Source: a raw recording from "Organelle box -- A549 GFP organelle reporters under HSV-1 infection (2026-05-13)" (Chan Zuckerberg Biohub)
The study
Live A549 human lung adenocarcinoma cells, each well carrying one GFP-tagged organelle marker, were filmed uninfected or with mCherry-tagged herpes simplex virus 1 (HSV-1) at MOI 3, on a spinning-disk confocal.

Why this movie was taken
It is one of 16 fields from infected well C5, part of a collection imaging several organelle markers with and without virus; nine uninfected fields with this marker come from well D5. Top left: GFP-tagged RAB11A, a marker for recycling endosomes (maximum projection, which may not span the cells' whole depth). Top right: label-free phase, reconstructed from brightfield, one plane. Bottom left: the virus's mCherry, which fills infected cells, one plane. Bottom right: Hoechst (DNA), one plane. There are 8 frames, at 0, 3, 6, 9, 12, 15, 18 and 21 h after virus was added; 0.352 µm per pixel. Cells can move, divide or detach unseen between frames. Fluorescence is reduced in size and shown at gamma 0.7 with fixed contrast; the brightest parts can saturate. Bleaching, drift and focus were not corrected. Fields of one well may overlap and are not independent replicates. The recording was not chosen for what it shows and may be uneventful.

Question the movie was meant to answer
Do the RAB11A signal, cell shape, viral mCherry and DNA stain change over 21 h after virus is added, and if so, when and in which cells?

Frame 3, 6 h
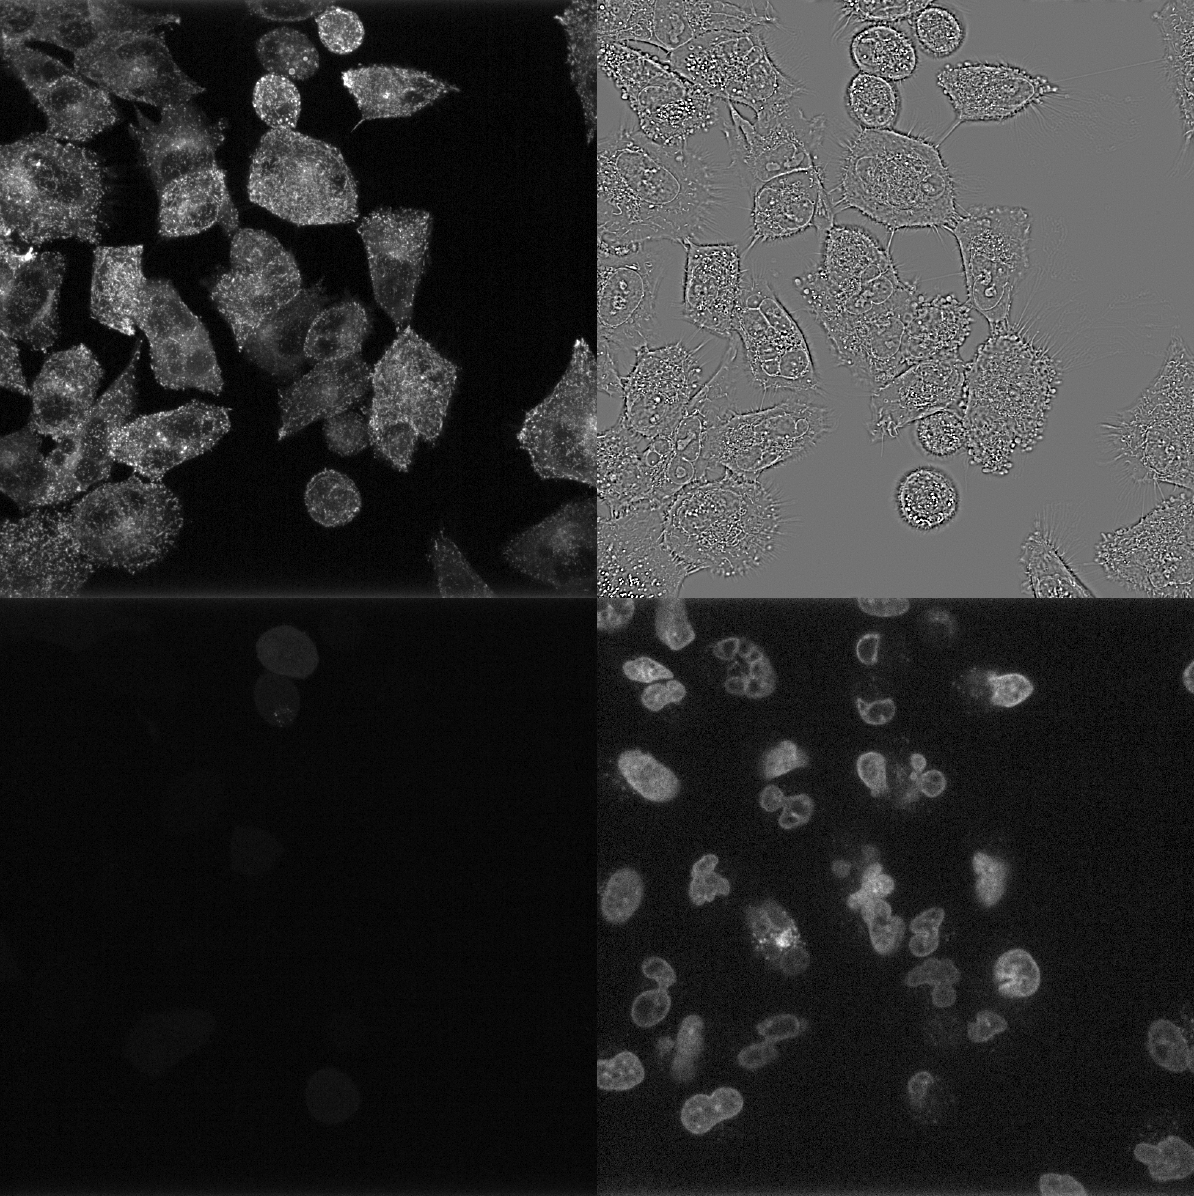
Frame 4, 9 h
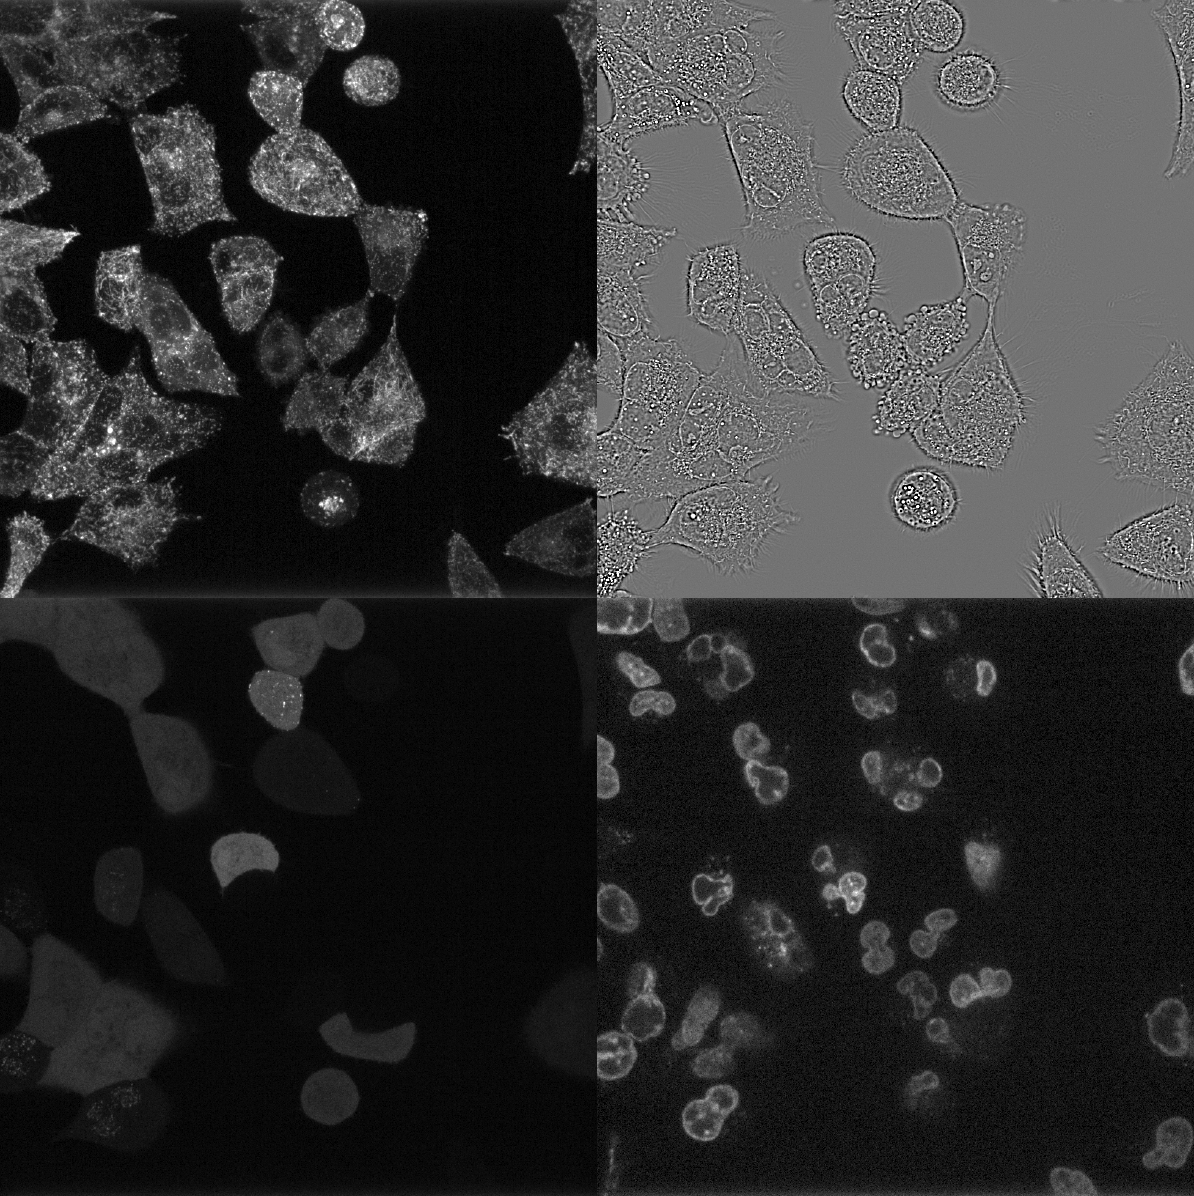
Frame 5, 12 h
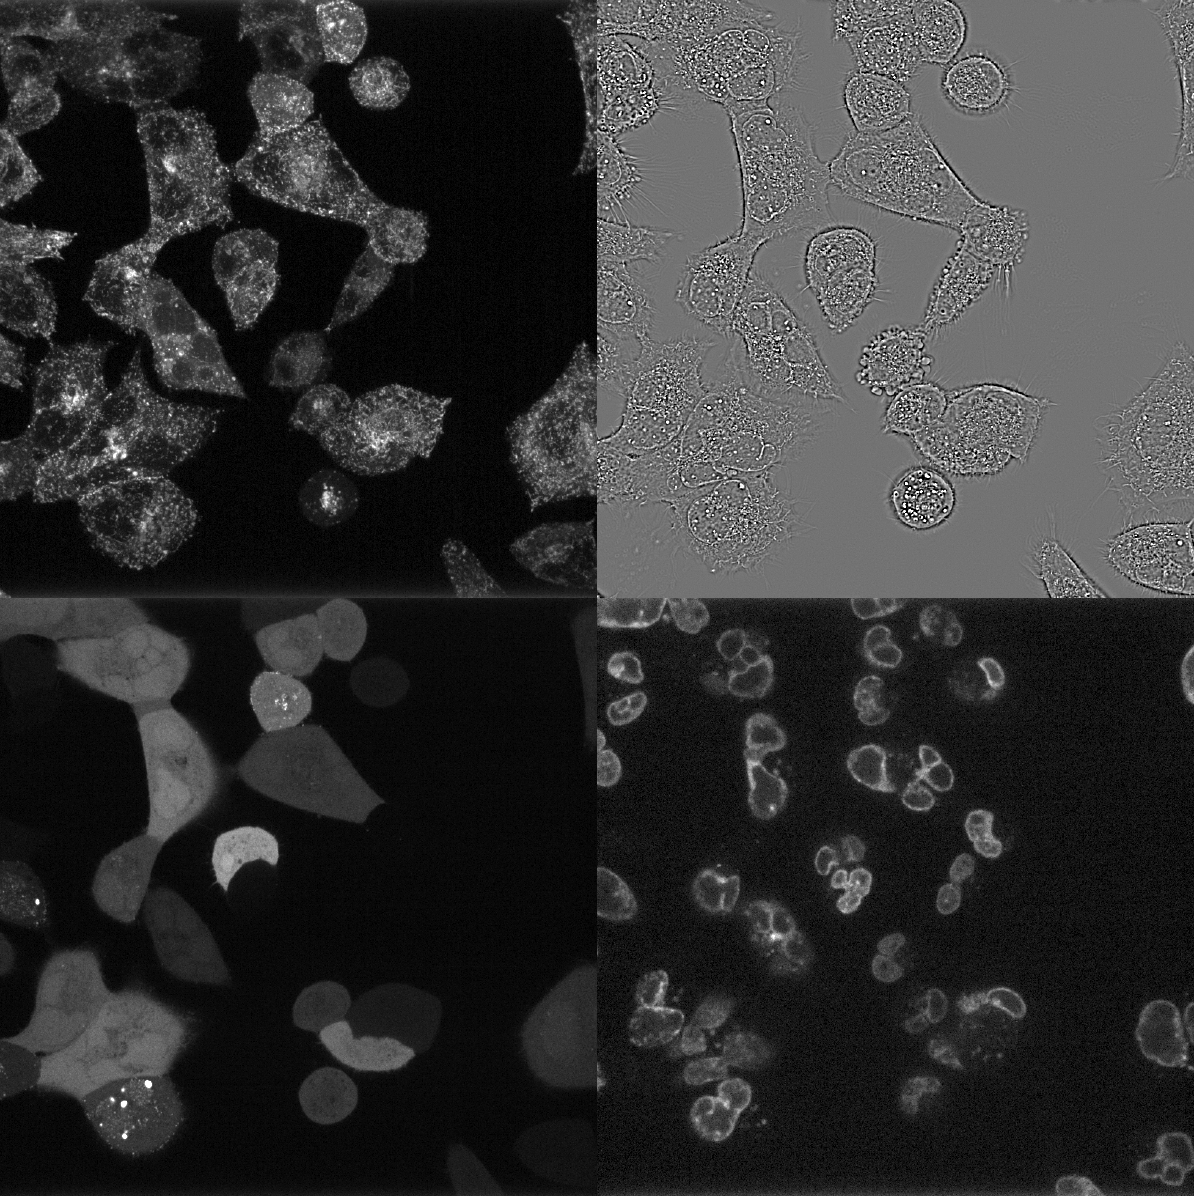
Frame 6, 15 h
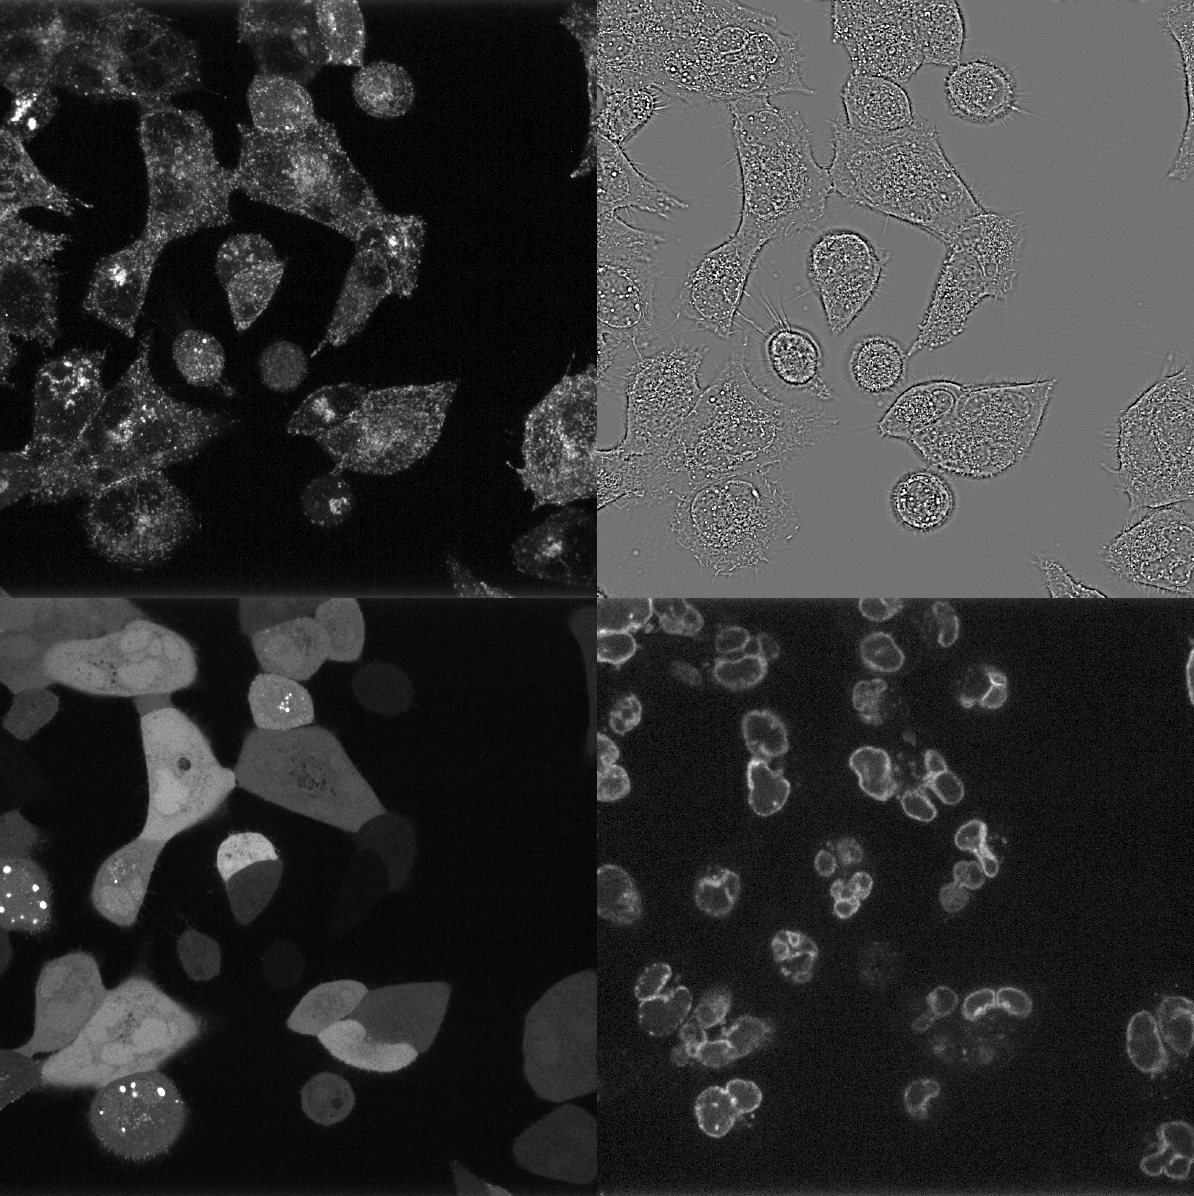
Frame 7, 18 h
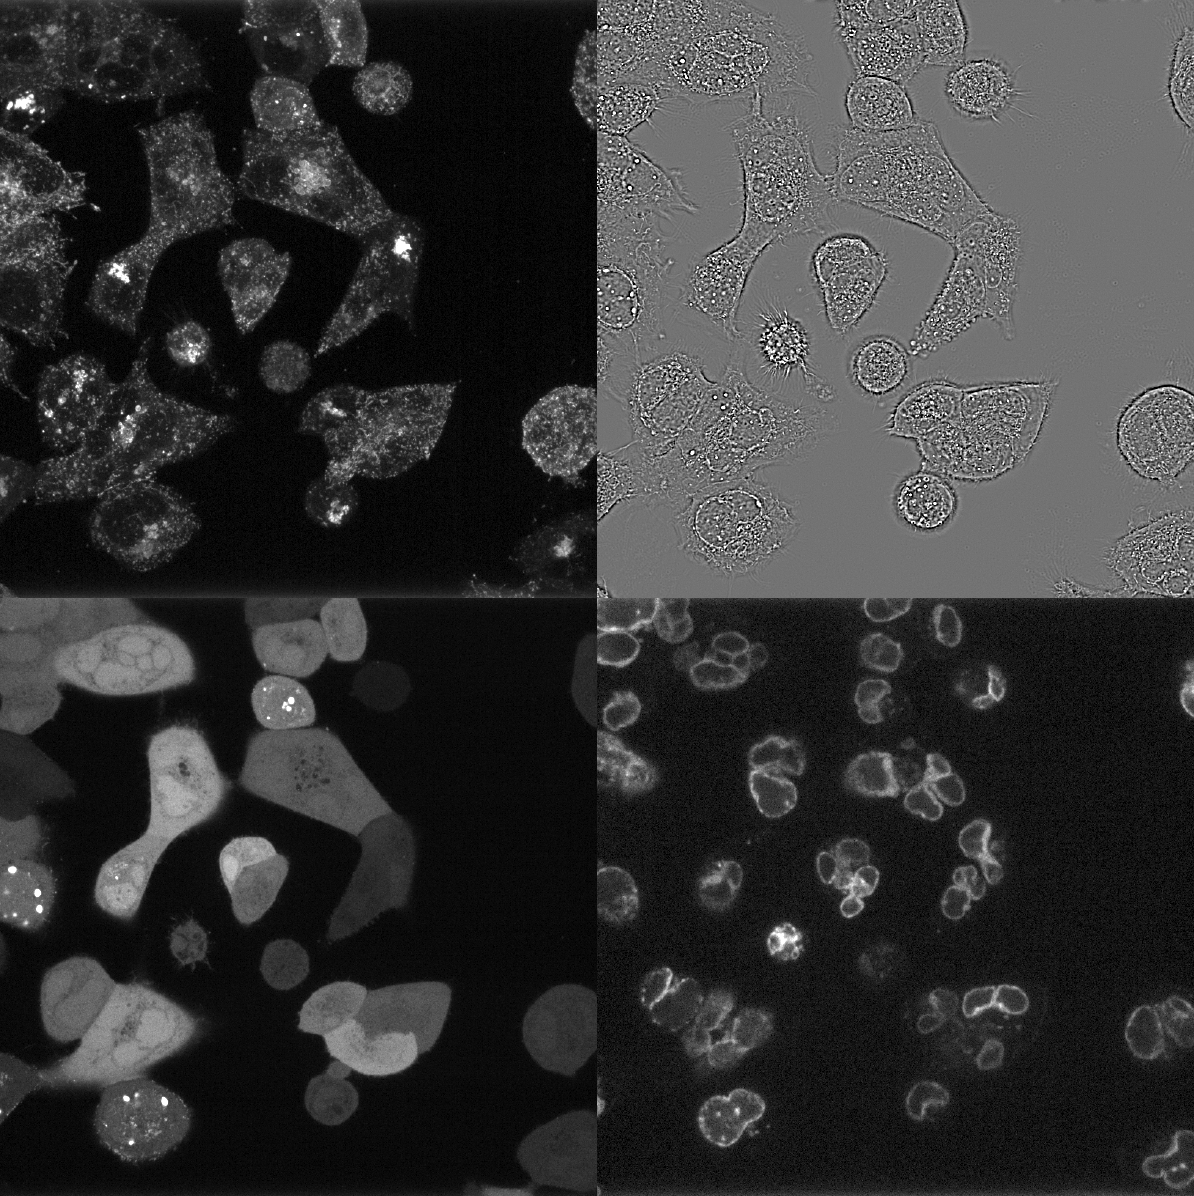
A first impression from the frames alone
Nuclear mCherry bodies grow and then break into many smaller ones in some cells while persisting in another. In the touching rounded cell, small mCherry spots are present early, gather into a few intense bodies at 12–18 h, and appear as several smaller, scattered spots at 21 h. The lower-left cell also goes from a few large bodies to many small ones between 18 and 21 h, whereas the left-border cell keeps large bodies. Growth followed by dispersal resembles a condensate or aggregate that changes state late in infection, perhaps as viral products are used or modified. This is a guess. Only one plane was imaged, so movement of bodies in depth can imitate breakup, although the left-border cell argues against a shift affecting all cells equally.

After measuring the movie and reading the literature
Viral clumps give way to specks, few cells
In 2 of 15 hand-picked cells infected with red-tagged herpes simplex virus, large bright clumps in the nucleus were replaced within three hours, in the single plane filmed, by many small specks, while 9 of 15 showed no such change; the clumps look like known aggregates of tagged viral capsid protein, and a true break-up was not shown.

The decisive test cannot be run: mCherry is one slice every 3 h, so total body volume and any act of splitting are invisible. What follows is in-plane only.

Herpes simplex virus builds capsids in the nucleus. Here some infected cells show mCherry specks at 6-9 h and large bodies by 12-15 h, often on condensed rim chromatin. Such bodies occur in all three other infected fields opened and in neither uninfected field (0 spots in 16 frames). Other infected cells are evenly filled, without bodies.

In 15 hand-picked cells with bodies, all from one well, I asked when the light share of large spots falls, spots multiply and light is mostly kept. Two cells pass at three of four thresholds, both at 18-21 h; four pass at some thresholds only; nine pass at none. In the lower-left cell large share falls 0.77 to 0.43 with light 133 to 118 thousand; in a cell of field_C_5_6, 0.76 to 0.50 with 124 to 116. The reader's left-border cell keeps six large bodies. The reader's upper cell grows bodies but then loses 31% of its light, and its main cluster sits beside the nucleus, so it supports growth, not nuclear break-up.

Controls cut both ways. Simulated blur lowers spot number and mostly raises large share, unlike the data, and brightening alone is too weak in the two passing cells. Across 44 intervals the fall does not follow changes in the Hoechst image (Spearman -0.17, p 0.27). Yet the lower-left cell shrinks 40% as its bodies go, its count hardly moves at the loosest threshold, and the other passing nucleus shows a larger section afterwards. A third, partial case gains light, so specks were added there. The single slice alone could therefore have produced the pattern by exposing another layer.

Identity is inferred. Look, place and timing match aggregates of tagged VP26, called dead-end products and dependent on tag, cell type and stage (nearest paper opened, PMC3432071; also PMC4664988). The record does not name the tagged gene.

I conclude that growth of the bodies is seen and of a known kind. Replacement by specks is seen in plane in 2 of 15 cells. Its cause is untested; I give real dispersal about 30%, and 22% to the full reading that capsid aggregates disperse. No source paper exists, and I found no report of such dispersal. Frequent mCherry z-stacks from 15 to 21 h, with light summed over each nucleus, would decide it.

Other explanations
1. Real dispersal, about 30%. For: light nearly kept (133 to 118; 124 to 116) while large share falls, at three thresholds. Against: 2 of 15 cells; no split seen; fails at threshold 60; saturation.
2. Simple defocus: rejected for this pattern. Blurring the earlier frame lowers spot number (27 to 10, 4, 3 in lower-left; 15 to 11, 6, 3 in C6-right) and mostly raises large share, the opposite of the data (36 spots, 0.43; 34 spots, 0.50). This does not reject a move to another layer.
3. Uniform brightening: brightening 1.5-fold raises counts (27 to 32; 15 to 20) but not to the level seen and does not lower large share in those two cells. It does explain part of the count rise, and in the upper cell the whole of it (27 versus 23 seen).
4. Field-wide focus drift: unlikely; left-border cell and C10 pair keep large bodies.
5. New specks added while old bodies stay: best fit for C6-kidney (large bodies 5 to 6 to 9, light 167 to 223).
6. Dying-cell fragmentation: not tested; lower-left nucleus still has an intact rim at 21 h.
7. Replication-compartment condensates: less likely by position on rim chromatin; no marker.

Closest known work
NEAREST: PMC3432071 (opened in passages). HSV-1 with tagged VP26 forms large nuclear aggregates containing VP5 and VP26, dependent on tag, cell type and stage, many without capsids, read as dead-end products; they resemble assemblons seen from 6 h and prominent at 16 h. Same: look, nuclear place, timing. Left as new: only the in-plane replacement of large bodies by specks in single cells followed to 21 h, cause unknown; not in the passages read.
PMC4664988 (opened in passages): review; assemblons as dead-end aggregates; construct dependence. No late break-up in passages read.
PMC8673650 (opened in passages): HSV-1 VP26-mCherry with Hoechst, Vero cells, 4-12 h, capsid motion. No aggregate dispersal in passages read.
PMC5977239 (opened in passages): aggregates are a persistent problem of fluorescent VP26 viruses; its own HSV-2 lacks them.
PMC2991270 (opened in passages): Hsc70-containing nuclear domains; not capsid bodies.
PMC8123221 (not opened, abstract only): ICP4 liquid-like compartments; different protein.

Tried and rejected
Went against the reading or limits it: upper cell fails the criterion at the main threshold (light 87 to 60) and its cluster is juxtanuclear; lower-left count does not rise clearly at threshold 60; 9 of 15 cells show nothing; kidney-cell light rises, so not a redistribution.
Went against my own section-change explanation: no correlation with Hoechst change, blur control goes the wrong way, kidney nuclear mask steady 4348 to 4362 px at 15-18 h.
Artefacts: x-y drift under 1 px; no GFP match to bodies; no spots in uninfected fields.
Problems: a first run of the 15-cell test returned no output and was rerun as a check. The closed Hoechst mask wrongly encloses the upper cell's cluster, so its a check numbers are not used. Boxes are fixed and neighbours can enter; cells and criterion were chosen after looking. Blur noise level was assumed. Literature searches found no dispersal report.
Could the excerpting of the data create it? The single slice could: a cell shifting in depth would swap large bodies for other specks. mCherry is not a projection or average; size reduction and 3 h spacing hide small bodies and splitting.

